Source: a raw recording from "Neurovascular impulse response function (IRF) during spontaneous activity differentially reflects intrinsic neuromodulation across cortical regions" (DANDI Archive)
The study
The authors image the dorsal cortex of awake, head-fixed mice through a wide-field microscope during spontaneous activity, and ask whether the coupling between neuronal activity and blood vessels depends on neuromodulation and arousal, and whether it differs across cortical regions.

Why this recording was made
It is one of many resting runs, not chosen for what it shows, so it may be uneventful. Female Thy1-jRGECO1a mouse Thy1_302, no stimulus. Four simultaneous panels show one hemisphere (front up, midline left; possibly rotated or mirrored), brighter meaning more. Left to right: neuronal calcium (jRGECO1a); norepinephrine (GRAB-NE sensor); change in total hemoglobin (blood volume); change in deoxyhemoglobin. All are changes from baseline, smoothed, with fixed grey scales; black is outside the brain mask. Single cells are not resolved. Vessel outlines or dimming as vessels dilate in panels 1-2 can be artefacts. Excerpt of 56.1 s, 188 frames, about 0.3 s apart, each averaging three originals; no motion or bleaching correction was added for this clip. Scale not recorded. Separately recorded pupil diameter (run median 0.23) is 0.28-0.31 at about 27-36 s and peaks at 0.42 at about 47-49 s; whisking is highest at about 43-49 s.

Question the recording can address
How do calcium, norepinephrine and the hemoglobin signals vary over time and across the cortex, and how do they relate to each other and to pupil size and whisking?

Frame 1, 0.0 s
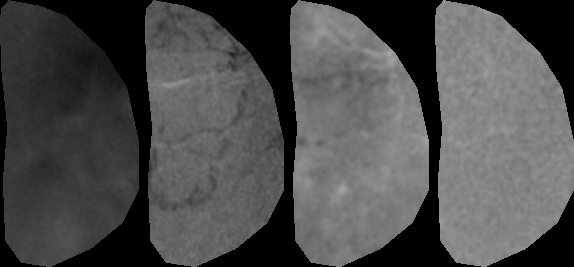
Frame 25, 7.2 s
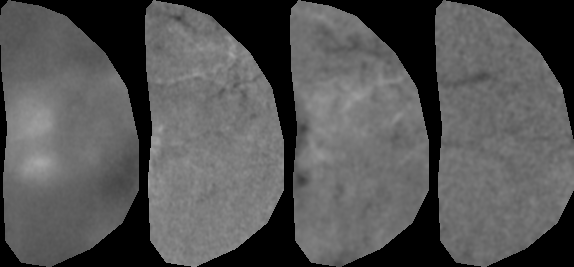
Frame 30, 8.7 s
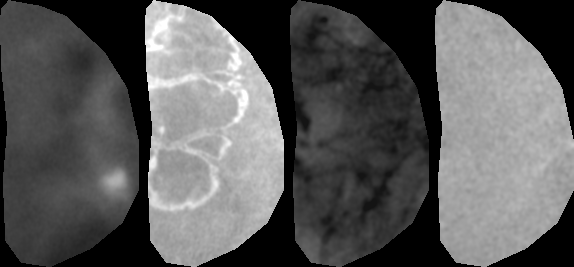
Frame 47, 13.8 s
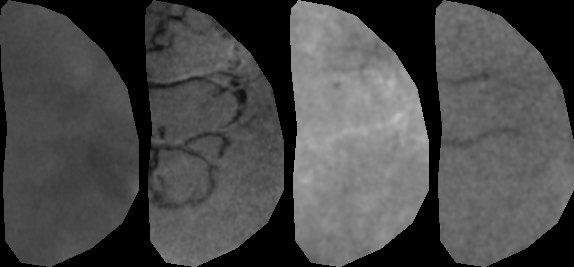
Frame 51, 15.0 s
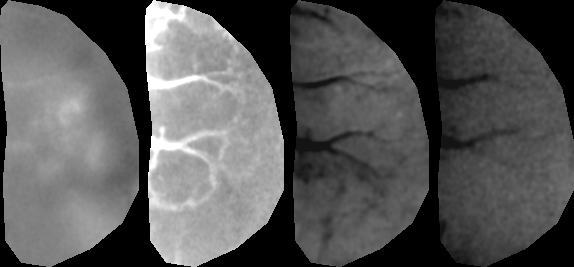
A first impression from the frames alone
Cortex-wide blood volume swings about every 3.3 s, well above ordinary vasomotion frequency. Measured in the notes: troughs come 2.7-3.6 s apart from 2.1 to 25.5 s, often without a matching burst, and deeper troughs are followed by deoxyhemoglobin surges. Known: vasomotion is usually near 0.1 Hz, while single breaths and heartbeats are much faster. Inference: modulated breathing, arterial pressure waves, repeated small movements or aliasing of a faster rhythm could cause it. Averaging three originals attenuates but does not exclude aliasing.

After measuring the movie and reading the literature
Mouse cortex blood volume swings every three seconds
In 5 of 6 short recordings, from 3 of 4 resting awake mice, the amount of blood across the imaged cortex rose and fell almost in unison every 2-4 seconds with only weak links to nerve-cell activity; body-wide blood-pressure waves are the likeliest cause but were not measured.

The cause was not testable here: no blood pressure, heartbeat or breathing was available. What follows separates what is seen from what is inferred.

Seen: between 2.1 and 25.5 s, mean total hemoglobin dips every 2.7-3.6 s (mean 3.34 s, CV 0.09). Scanning whole noise traces for any equally regular run gives p=0.001-0.005, so hindsight alone does not explain it. The 0.30 Hz peak is six times the background. Later intervals loosen to 2.4-6.6 s.

The hemisphere moves nearly together: tiles differ by about 5 degrees, and tissue away from vessels swings almost as much as the average, so shifting vessel edges are not the cause. Deoxyhemoglobin peaks 0.3 s after each trough and higher after deeper ones (r=-0.79, n=15), as expected from a brief drop in inflow.

A peak at 0.27-0.48 Hz occurs in 5 of 6 movies from 3 of 4 mice; movie 977 lacks it. The regular train is rarer: it passes clearly in two movies, partly in a third.

Inferred: rodent Mayer waves are, from established knowledge, faster than the human 0.1 Hz, and pressure waves should reach all vessels at once (PMC12159494). I give systemic pressure or sympathetic drive 55%. In six of six movies calcium couples to blood volume less in this band than at slower frequencies, with no common phase, whereas the two hemoglobin signals keep a phase of 114-140 degrees.

Several results count against this. Calcium coherence still exceeds its limit in 5 of 6 movies, and 041 has its own calcium peak at 0.35 Hz. The calcium-removal test fails cross-validation and decides nothing. Synchrony is no greater than at slow frequencies in three of six movies.

Processing could matter. Averaging three frames folds 3 Hz breathing to 0.3 Hz, but at 11% amplitude, and the peak also occurs with two-frame averaging, where a different frequency would be needed. A heartbeat near 10 Hz, sampled at 10 Hz with 2-8 ms exposures, would pass untouched, and simulated heart-rate wander does not smear it away. I keep it at 8%, because three mice would need nearly 10 Hz hearts and deoxyhemoglobin swings as much as total hemoglobin in all six movies.

The nearest opened paper, PMC4922613, reports wide-area hemodynamic fluctuations in awake mice without this rhythm. A paper on Mayer waves in mice exists by title but could not be opened. The source paper was not readable.

This is a real swing, most likely ordinary vascular physiology. It may leak into the norepinephrine channel (coherence 0.95-0.98 in three of six movies).

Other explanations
1) Local vasomotion or fast neurovascular coupling (20%). For: weak calcium coherence above the limit in 5 of 6 movies; 041's calcium peak; awake-mouse vasomotion reported at 0.05-0.25 Hz (PMC12361817 abstract) or mainly <0.3 Hz (PMC11023696). Against: small phase spread; inconsistent Ca-HbT phase. The calcium-FIR test is weak: in-sample 61-106% of band power remains, but the cross-validated version (72-151% remains) has R2 -0.60 to 0.03, so it cannot predict even slow HbT and decides nothing.
2) Modulated breathing, sighs or repeated movements (10%). For: no respiration trace; binned HbT correlates with whisking 0.73 and pupil 0.61; motion proxy R2 up to 0.43 (038). Against: flat tissue moves nearly as much (r 0.99-1.00).
3) Heartbeat aliased by 10 Hz sampling (8%). For: exposures typically 2-8 ms (PMC11177117); a beat at 9.7 or 10.3 Hz appears at 0.3 Hz and passes the averaging at gain 0.99. My first argument, that a wandering heart rate would smear, fails: simulated rates with SD 0.05-0.4 Hz keep 72-100% of the power above 0.2 Hz at 0.2-0.6 Hz. Against (inference): heart rate must sit within about 0.5 Hz of 10 Hz in three mice; band HbR is as large as or larger than HbT in 6 of 6 movies (0.55-0.92 vs 0.32-0.58 uM), odd for an arterial pulse.
4) Breathing folded down by our frame averaging (3%). 3.03 or 3.63 Hz folds to 0.30 Hz in three-frame averages at gain 0.10-0.11; two-frame averages need 4.7 Hz instead. Peaks occur under both, and a ninefold larger raw swing would be needed.
5) Registration motion alone (2%).
6) Norepinephrine-driven constriction (2%): the panel mirrors HbT at zero lag (r -0.84), more like residual absorption.

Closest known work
Nearest opened: PMC4922613 (passages), awake mouse visual cortex: large hemodynamic fluctuations shared over wide areas and correlated with pupil. Same: a global component beyond local neural signals. Differs: no 0.3 Hz rhythm in the passages, green light only, no simultaneous calcium. What this movie adds: the frequency, the HbT-HbR phase and the weak calcium coherence.
Nearest by title, NOT opened: Bumstead et al. 2017, 'Cerebral functional connectivity and Mayer waves in mice: Phenomena and separability', PMC5381445 (not in the open collection; seen in the references of PMC5648115). Its frequency and conditions are unverified.
PMC5648115 (passages): mouse calcium and hemodynamics at 0.08-0.4 Hz; cites best calcium-HbT correlation near 0.21 Hz, a neurovascular reading that opposes mine.
PMC10592480 (passage): awake Thy1-jRGECO1a imaging; names systemic pressure as a possible unmodelled source.
PMC11023696 (passages): awake-mouse vasomotion mainly <0.3 Hz.
PMC12361817 (abstract, one passage): vasomotion 0.05-0.25 Hz in awake mice.
PMC12159494 (passage, a check, rat): Mayer waves should appear in all vessels at once; places them near 0.1 Hz.
PMC7758068 (passages): [HbT] across arousal; no match for Mayer or 0.3 Hz.
PMC8652350 (opened, no match): Mayer waves in fNIRS.
PMC8920489 and PMC13345138 (opened, no match).

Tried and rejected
Rejected as sole cause: coloured noise; motion (flat tissue); display clipping (at most 10% of HbT pixels white and none black in any frame).
My own arguments withdrawn: heart-rate wander excludes aliasing (refuted by simulation); calcium FIR shows independence (fails cross-validation); synchrony is specific to the band (not so in 3 of 6); calcium coherence near null (it exceeds the limit in 5 of 6).
Trough-triggered calcium exceeds its null in the main movie only (1 of 6).
Could not be run: raw 10 Hz spectra, pressure, ECG, respiration, 0.3 Hz coherence with pupil or whisking. Even the 10 Hz data could not exclude an aliased heartbeat.
Processing: three-frame averaging and decimation cannot easily create the peak from breathing (gain 0.11) but would pass an alias already in the 10 Hz data. Excerpting favours high pupil variability, so prevalence over whole runs is unknown.

